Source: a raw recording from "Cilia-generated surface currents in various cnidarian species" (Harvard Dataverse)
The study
Live cnidarians of many groups (corals, anemones, octocorals, hydrozoans, jellyfish and others) were filmed after a concentrated suspension of fluorescent beads was applied, to trace any water movement along the body surface. There are usually three specimens or colonies per species; no treatments or controls are recorded.

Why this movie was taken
It is one of three Xenia colonies filmed with 63-75 µm beads, as part of the comparison across species. Xenia is a soft octocoral, a fleshy colony of eight-tentacled polyps. Beads appear as pink, red or orange dots; cilia are not labelled. The archive lists red fluorescence lighting, but it appears to be white light (inferred). Single magnified colour view; any round black border is the edge of the optics. Excerpt of 300 frames, 0.1001 s apart, from 12.0 to 41.9 s of a 130 s video; one frame in three kept, shrunk 2.25x. When the beads were applied, the scale and the animal's orientation are unknown; glow enlarges the beads. Whole-view shifts and focus or brightness changes can come from the camera or operator. Beads can also move by sinking, leftover flow or the animal's own movements, and can stick in mucus.

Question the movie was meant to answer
Do beads move along the surface of the colony, and if so, where, in which direction and how steadily?

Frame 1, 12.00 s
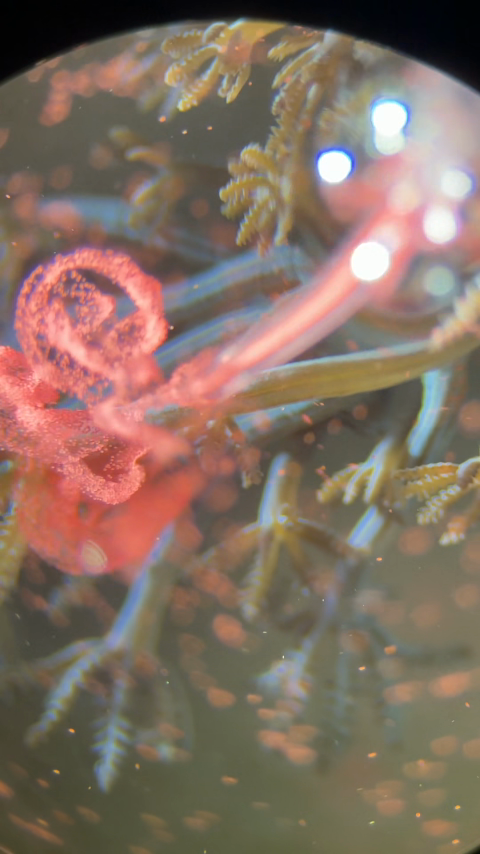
This Xenia colony is a group of soft, fleshy polyps, each with a slender stalk and a crown of eight tentacles edged with side branches, the pinnules. In xeniids generally, muscle contracting against water-filled body cavities and soft mesoglea bends the tentacles, and many species pulse their crowns, which stirs water and aids gas exchange for the symbiotic algae in their tissues. Ciliated epithelium can also move water and mucus over cnidarian surfaces, without any muscle movement. The beads test whether such transport occurs here: steady, directed travel close to tissue would suggest cilia, whereas rhythmic displacement in step with the tentacles would suggest muscle.

At this moment the polyps are extended, with open, feathery crowns on long stalks and no sign of general withdrawal. Beads are scattered through the surrounding water, but a dense mass curls beside the stalks at the end of a straight stream. That scroll probably marks suspension still being delivered, or only just delivered, and rolling up in its own flow; beads bound in mucus are an alternative. Early bead motion could therefore reflect injection and sinking. A single frame cannot show whether the crowns are pulsing or the surface is carrying beads.

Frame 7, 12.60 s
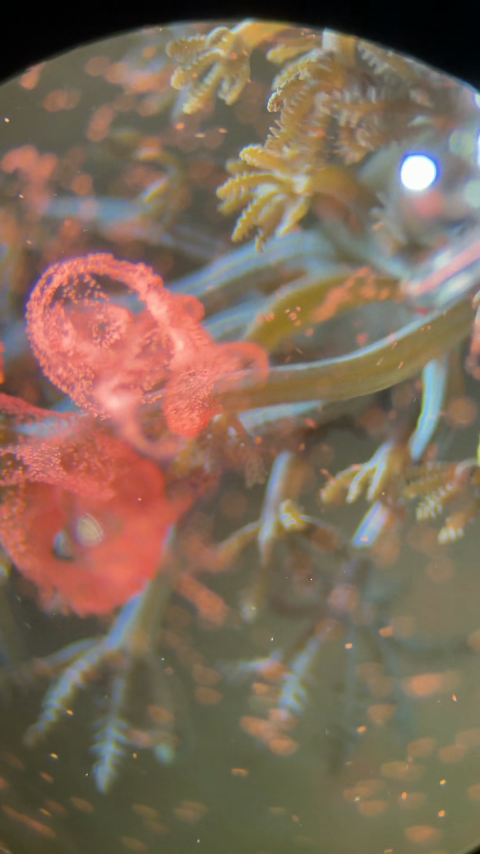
The colony is still receiving its beads, so the movement here is imposed on the polyps. The straight stream in my first note now looks like suspension inside a transparent delivery tip. Its last bead column comes out as a fresh rolled puff beside the stalks, an air bubble follows at about 12.2 s, and the tip then draws back. This favours jet-driven vortices over mucus for the scrolls, which shift and spread within tenths of a second.

The polyps stay extended through this jolt. The foreground stalk bends more, probably passively as fluid and tip push past its soft, water-filled tissue, and the nearby crown shifts only slightly, with no clear pulse. Withdrawal could still come later, since 0.6 s is short for a response. A patch of beads now lies along one stalk, either resting on it or drifting close in front; whether mucus holds it or cilia move it can be judged only once the injected flow dies away.

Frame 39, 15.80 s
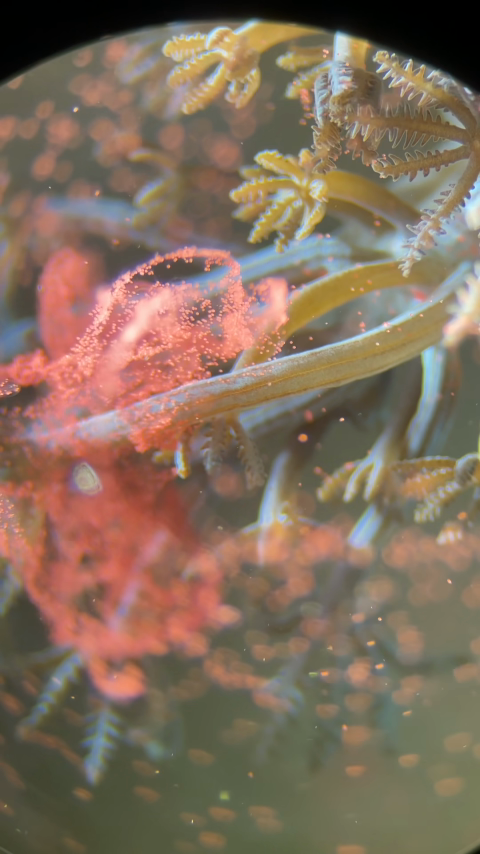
The colony is already pulsing, although injected water dominates bead transport. The uppermost crown closes from about 12.8 s, is tightest near 13.3 s and has reopened by about 14 s, while the delivery tip sweeps back past the stalks until about 13.5 s. A second crown, hanging beside the large one, bunches quickly at 15.7 s with no new contact. The first fold could be a reaction to the tip, but the second looks spontaneous, so local bursts of tentacle muscle are likely; the large crown and the small one beside it stay open. The foreground stalk has straightened by 13.7 s and then changes little, probably by passive elastic rebound of mesoglea and water-filled cavities, though muscle could contribute.

The bead scrolls first deform quickly, then stretch and loosen more slowly, as expected of a decaying jet with some sinking. The ring behind the stalk shears and thins, while the lower cloud breaks into clumps. No bead stream stays tied to the stalk surface, so ciliary transport is not evident, although this residual flow could mask it. The earlier bead patch has left its stalk, which favours loose, drifting beads over firm mucus capture; the scattered beads now over the foreground stalk may be attached or just passing in front.

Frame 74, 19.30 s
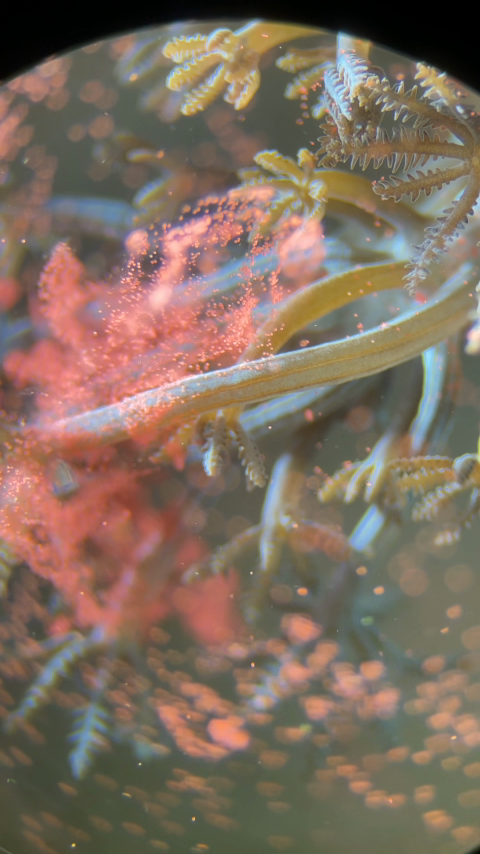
The colony is pulsing, with polyps folding at different times while their stalks hold almost still. The hanging crown reopens by about 17 s, just as the uppermost crown narrows, tightest near 17.2 s and open again by 18 s. The large crown starts at 17.2 s, gathers most near 17.7 s and spreads again soon after 18 s; the hanging crown then bunches afresh from 18.8 s, about 3 s after its last fold, and is still closed at 19.3 s. Tentacle muscle probably drives the folding: in isolated Xenia umbellata polyps a short stroke led by the tentacle bases is followed by a slower reopening (PMC12377810). Elastic mesoglea may help that return. Repeated reopening makes a withdrawal response to the beads unlikely.

Beads now move in ways that sinking alone cannot explain. The upper scroll breaks up as its rim drifts up toward the small open crown, while a clump below travels steadily outward and downward, away from the stalks, so the two diverge. Pulsing may be adding to the leftover jet, although neither drift visibly reverses with the crowns. Along the foreground stalk, no directed stream follows the tissue, so ciliary transport remains undemonstrated.

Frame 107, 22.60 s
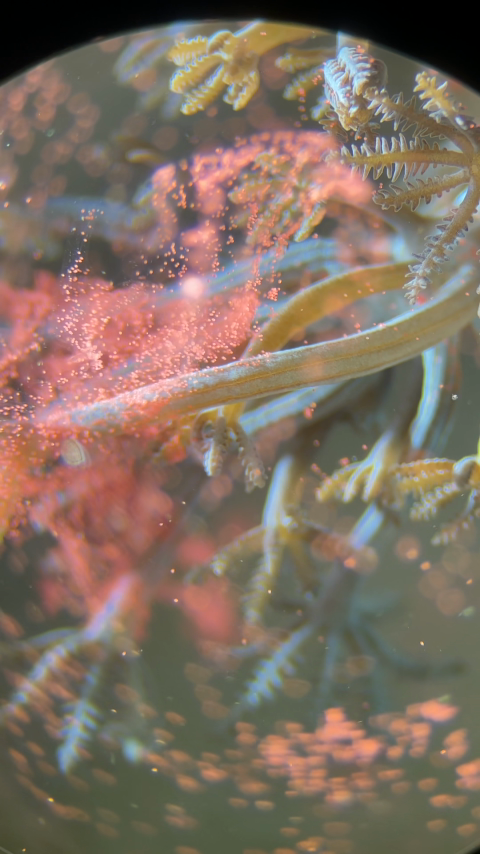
The large crown repeats its pulse, which supports a rhythmic muscle action over a one-off startle. Its tentacles stay spread until 20.7 s, are most gathered near 21.3 s and spread again by about 22 s, roughly 3.5 s after its earlier fold began. A lower polyp to the same side folds and reopens almost with it. The uppermost crown starts later, at 21.1 s, and is tightest near 21.6 s. The hanging crown, which was still reopening at 19.5–20.5 s, bunches again from 22.0 s and is closed at 22.6 s, so the polyps still keep separate timing. A deeper polyp unfolds by about 21.0 s and then holds its tentacles out. The stalks stay nearly still, so the work is confined to the crowns.

The lower bead clumps drift steadily away from the stalks and downward in the view, without reversing during the folds. One has sped up sideways since about 16 s while its descent has slowed, which fits neither a dying jet nor sinking alone. The upper bead band slides across the small crown toward the large one and thins. Crown pulses could be drawing it there, but a slow eddy fits as well. Beads passing the small crown do not visibly collect on its tentacles, and no stream follows the foreground stalk, so ciliary transport remains unshown.

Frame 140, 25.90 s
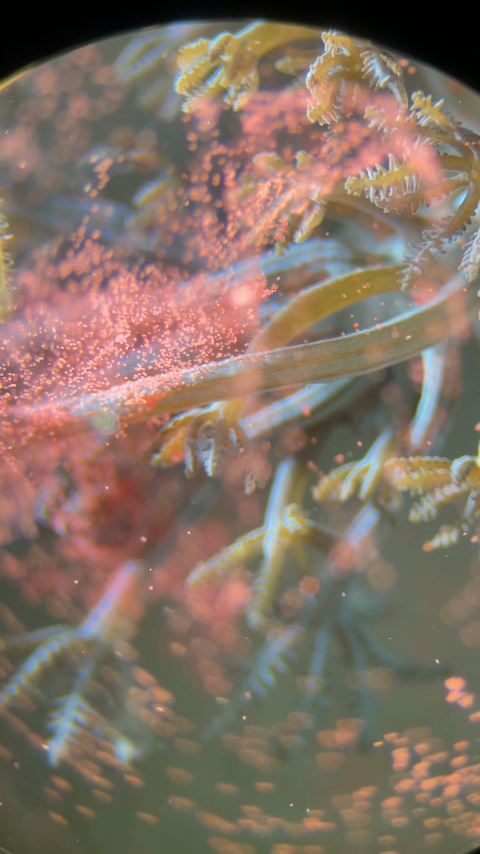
The large crown completes a third fold. It stays open until about 24.8 s, bends its tentacles sharply inward near 25.4 s and is only partly reopened at 25.9 s. Its folds have started 3.5 s and then 4.2 s apart, with closing brief relative to the open hold, which suits repeated bursts of tentacle muscle. The uppermost and hanging crowns start folding within about 0.2 s of it and are both tight near 25.2–25.4 s, although a cycle earlier the three were spread over more than a second. That could be slightly different independent rhythms drifting into line; it does not show coordination.

The bead band slides past the small crown and in among the large crown's tentacles. It was already advancing during the open hold, so background flow probably carries it, with pulsing perhaps adding to the mixing. The lower clump keeps drifting, now mostly sideways and without slowing, and does not reverse at the fold. A few beads on the arched stalk, by contrast, barely move, suggesting resting or mucus-held beads and no visible surface transport there.

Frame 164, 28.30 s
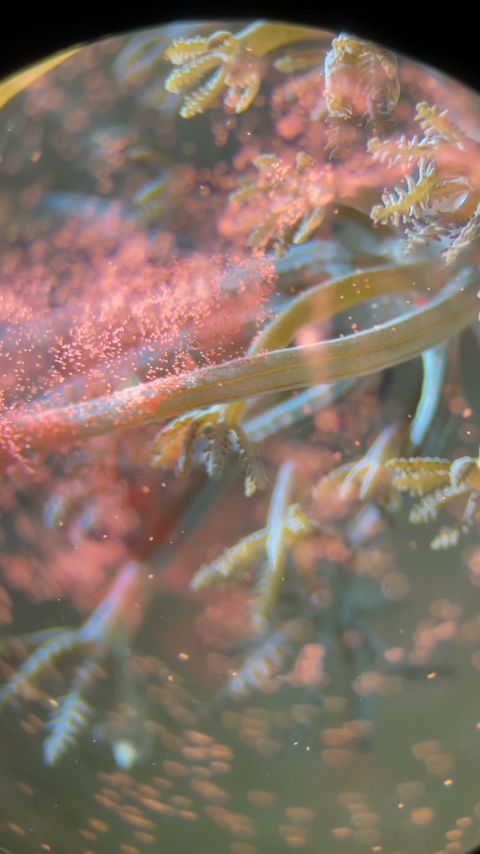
The large crown finishes reopening by about 26.3–26.7 s, holds its tentacles spread until at least 27.9 s, then curls them inward from about 28.0 s. This fourth fold starts only about 3.1 s after the third, which supports continued short muscle contractions between longer open phases but a somewhat variable interval. The hanging crown above it begins to bunch at about 27.5 s and is closed by 27.7 s, slightly ahead. The uppermost crown, which folded with these two last time, stays open now, so that near match was probably not coordination. The small crown between the bead band and the large polyp also stays open.

Beads reaching that small crown slow down, and a cluster stays over its tentacles. This weakens my earlier view that they simply pass by: pinnules or mucus may now hold some, although slack water could also keep them there. Beads on the arched stalk and the front of the dense mass above the foreground stalk hardly advance, while the lower clump drifts out of view. Currents therefore differ locally, with no evident directed transport along the stalk surfaces.

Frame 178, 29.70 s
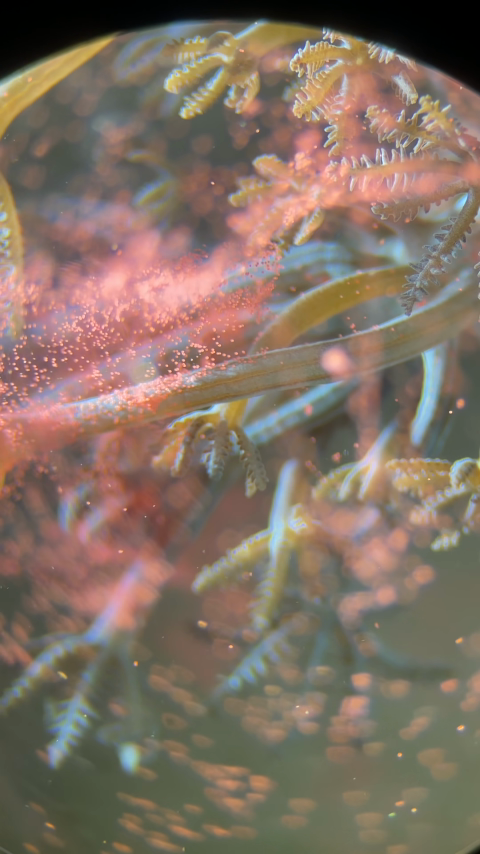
The large crown ends its fourth fold. Its tentacles are still gathered at 28.5 s, unfold quickly by about 28.8–29.0 s, then settle more slowly into a wide spread by 29.7 s. Fast then slow reopening fits elastic recoil of bent mesoglea, perhaps slowed by drag on the pinnules, though muscle could help. The hanging crown above it starts opening slightly earlier, by 28.3 s, so the two polyps remain close in time but not synchronous. The uppermost crown still has not folded, more than 4 s after its last fold began, so pausing differs between polyps too. The stalks hold still, and a pinnate tentacle spreads into view at the colony's far left.

A bead clump among the lower polyps drifts steadily outward and downward, with no visible jerk or reversal as the crowns open, which favours background flow plus sinking. A blurred clump crosses the foreground stalk diagonally rather than following it, so it does not support ciliary transport. Beads over the small crown thin, exposing its tentacles, which weakens my suggestion of mucus or pinnule capture; some remain at its lower edge.

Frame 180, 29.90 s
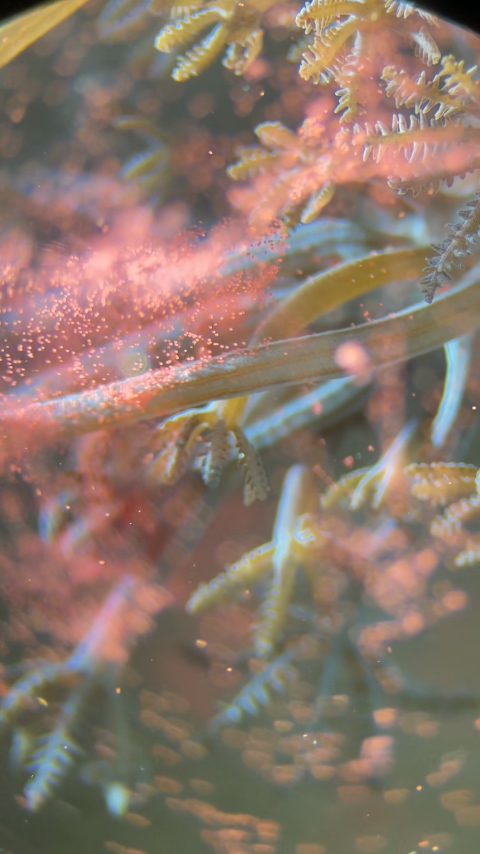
The colony shows no distinct new action in this 0.2 s. The large crown stays spread in the open phase after its fourth fold, and nearby polyps keep their tentacle postures, with no new curl or withdrawal. The whole view enlarges and shifts, so the apparent outward movement of crowns and stalks is not polyp extension, and the far-left tentacle's disappearance is not retraction.

Judged against the tissue, the few beads over the arched stalk keep nearly the same arrangement, and those above the foreground stalk also hold their places along it. This agrees with resting or mucus-held beads, or with slack water beside the tissue, but slow ciliary transport could be undetectable over so short a time. The blurred clump in front of the foreground stalk also barely advances relative to it. The lower beads' downward displacement is largely shared with nearby polyps, so it adds no secure evidence of sinking or flow.

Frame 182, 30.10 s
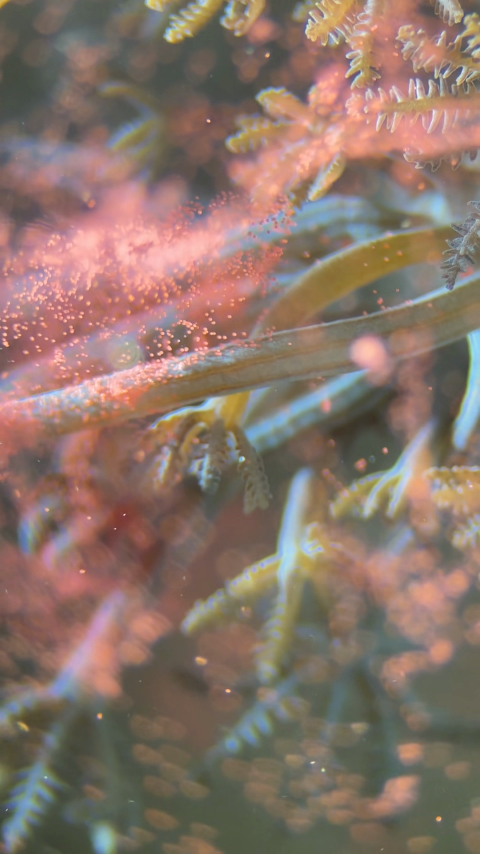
The colony remains in a quiet interval: the large crown, now partly cut off by the enlarging view, keeps its visible tentacles spread, and the lower polyps hold their postures, with no curl or withdrawal. This fits the open phase of its cycle, since the fourth fold began about 2.1 s ago and earlier folds came roughly 3–4 s apart. The outward spreading of tissue and beads together is the continuing magnification, so it is neither crown opening nor stalk extension.

Relative to their polyps, the beads gain little. The ring of beads beside the foreground stalk keeps its pattern, and the few next to the lower crown's tentacles keep their spacing from the tissue. Near-tissue water therefore seems almost still between folds, or some beads rest on the surface or in mucus. This brief view shows no ciliary stream but cannot exclude a slow one.

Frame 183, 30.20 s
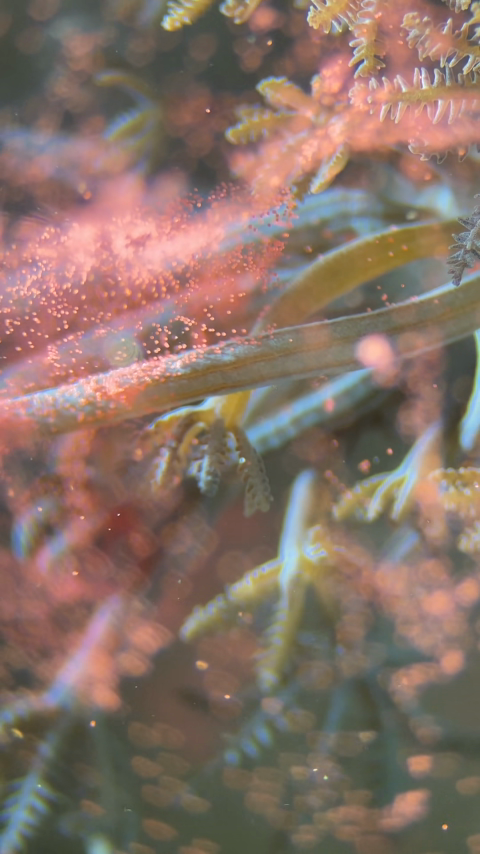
The colony stays in its quiet, open phase: over this 0.1 s no crown visibly curls, the lower polyps keep their tentacle postures, and the stalks do not bend. The visible part of the large crown keeps its tentacles and pinnules spread, about 2.2 s after its fourth fold began, so this pause still fits its earlier cycles.

Blurred beads beside the lower polyp move slightly farther outward and downward than its nearest tentacles, but out-of-focus pinnules of another tentacle shift downward by a similar amount. The continuing enlargement, acting differently at different depths, could explain this, so it does not establish drift or sinking. The beads along the foreground stalk and the few over the arched stalk keep their places against the tissue, consistent with slack water or resting beads. No surface stream appears, but this interval is too short to rule out slow ciliary transport.

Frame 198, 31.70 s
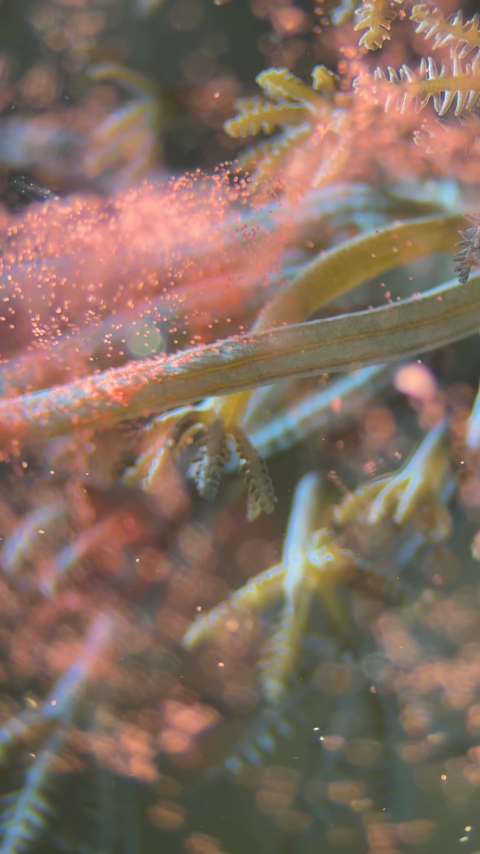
A lower polyp, beneath the foreground stalk, now folds. Its outstretched tentacle stays spread until 31.0 s, is gone by 31.2 s, and a bent one then appears tucked beneath the crown. A change this fast, with neighbouring polyps holding their postures, points to a local burst of tentacle muscle. The large crown's visible tentacles remain spread; others leave the view with the slight continuing enlargement, so a fifth fold is not established.

Bead drift goes on regardless of this fold. Blurred beads had begun clearing from the central lower polyp beforehand, and a clump slides off the lower-left stalk outward and downward, crossing rather than following it. The blurred clump by the foreground stalk slips diagonally past its edge, confirming that it was loose, despite barely advancing earlier. Residual flow and sinking fit these paths better than cilia. Beads crusting the stalk and a small pair near the folding crown stay put, so rest or mucus probably holds them.

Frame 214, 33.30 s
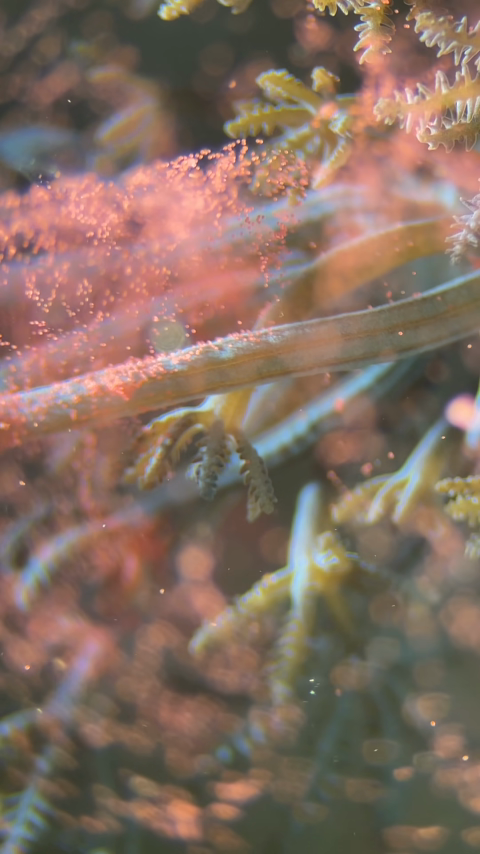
The large crown now makes the fifth fold that I could not establish before. Its visible tentacles remain out until about 32.3 s, gather most near 32.9 s and are spreading back into view by 33.3 s. It starts 4.3 s after the fourth fold, against 3.1–4.2 s before, so brief bursts of tentacle muscle continue at slightly uneven intervals. The lower polyp that had just folded brings its outstretched tentacle back by 31.9–32.2 s, about a second after tucking it, before the large crown moves. The small crown stays open. At the lower left, two curved tentacles of a blurred polyp shift inward and downward together, either a separate fold or the whole crown being carried.

The upper bead band advances toward the large crown both before and during the fold, and its front now overlaps the small crown's lower tentacles, so background flow still probably carries it. Lower clumps continue outward and downward without reversing. Beads crusting the foreground stalk keep their pattern while loose particles drift past, including a blurred disc moving parallel to the stalk. That contrast supports held beads beneath moving water, rather than surface transport by cilia.

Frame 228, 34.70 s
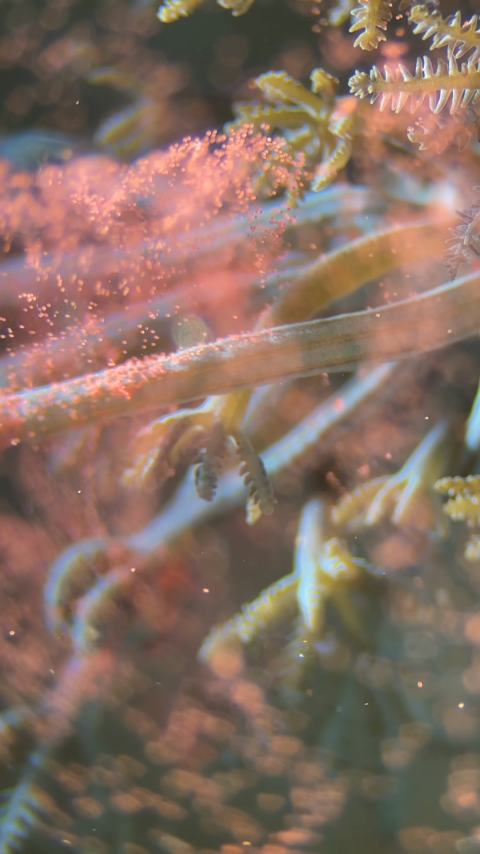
One polyp swings bodily while the pulsing crowns are at rest. At the lower left, the blurred polyp's stalk comes into view from about 33.5 s and moves with its crown toward the colony's middle, so the tentacle shift I noted is at least partly sway. Its two curved tentacles also bow more tightly by 34.7 s, which may be slow tentacle muscle or water bending them. The large crown completes its fifth cycle, its reappearing tentacle straightening outward soon after 33.3 s as in earlier recoveries, and stays open. The central lower polyp's hanging tentacle also shortens from view by about 34.5 s while its left tentacle stays extended, perhaps an early or partial fold or a tilt of the crown.

Bead paths do not follow the crown cycle. A loose, blurred particle descends steadily past the extended left tentacle tip without being visibly captured, fitting flow plus sinking. The upper band barely advances at the open small crown, so transport there has slowed. Beads crusting the foreground stalk still hold their pattern as the blurred disc creeps alongside, so ciliary carriage remains unshown.

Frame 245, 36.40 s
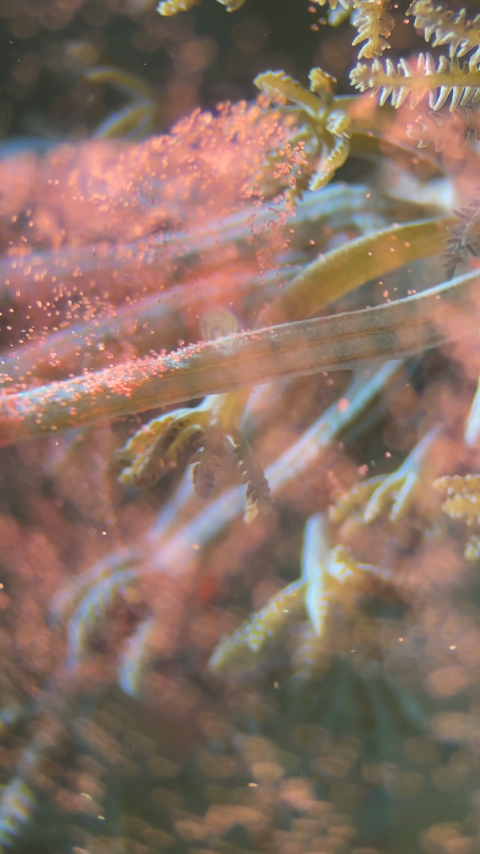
The lower-left polyp keeps swinging as its tentacles go from inward bowing to partial unfolding. Its two curved tentacles separate from about 35.6 s, and one reaches outward and looks straighter by 36.1–36.4 s, while the stalk carries both toward the colony's middle. Straightening could be mesoglea recoiling as muscle relaxes, or a passive effect of the swing. The central lower polyp keeps its left tentacle extended, which weakens my suggestion of an early fold there. The large crown's visible tentacles stay spread about 4 s after its last fold began, with no sixth fold yet evident.

Some beads stay fixed to tissue while the water around them moves. One keeps its place on the stalk behind the lower polyps, and the small group beside the neighbouring crown has kept its arrangement since I first noted it, which favours resting or mucus capture. Nearby, a tiny pale particle rises steadily, so sinking cannot explain all the drift. The upper band slowly covers more of the small crown's near tentacles, and the blurred disc creeps along the foreground stalk past unmoving crusted beads. Slow background flow therefore remains likelier than ciliary carriage.

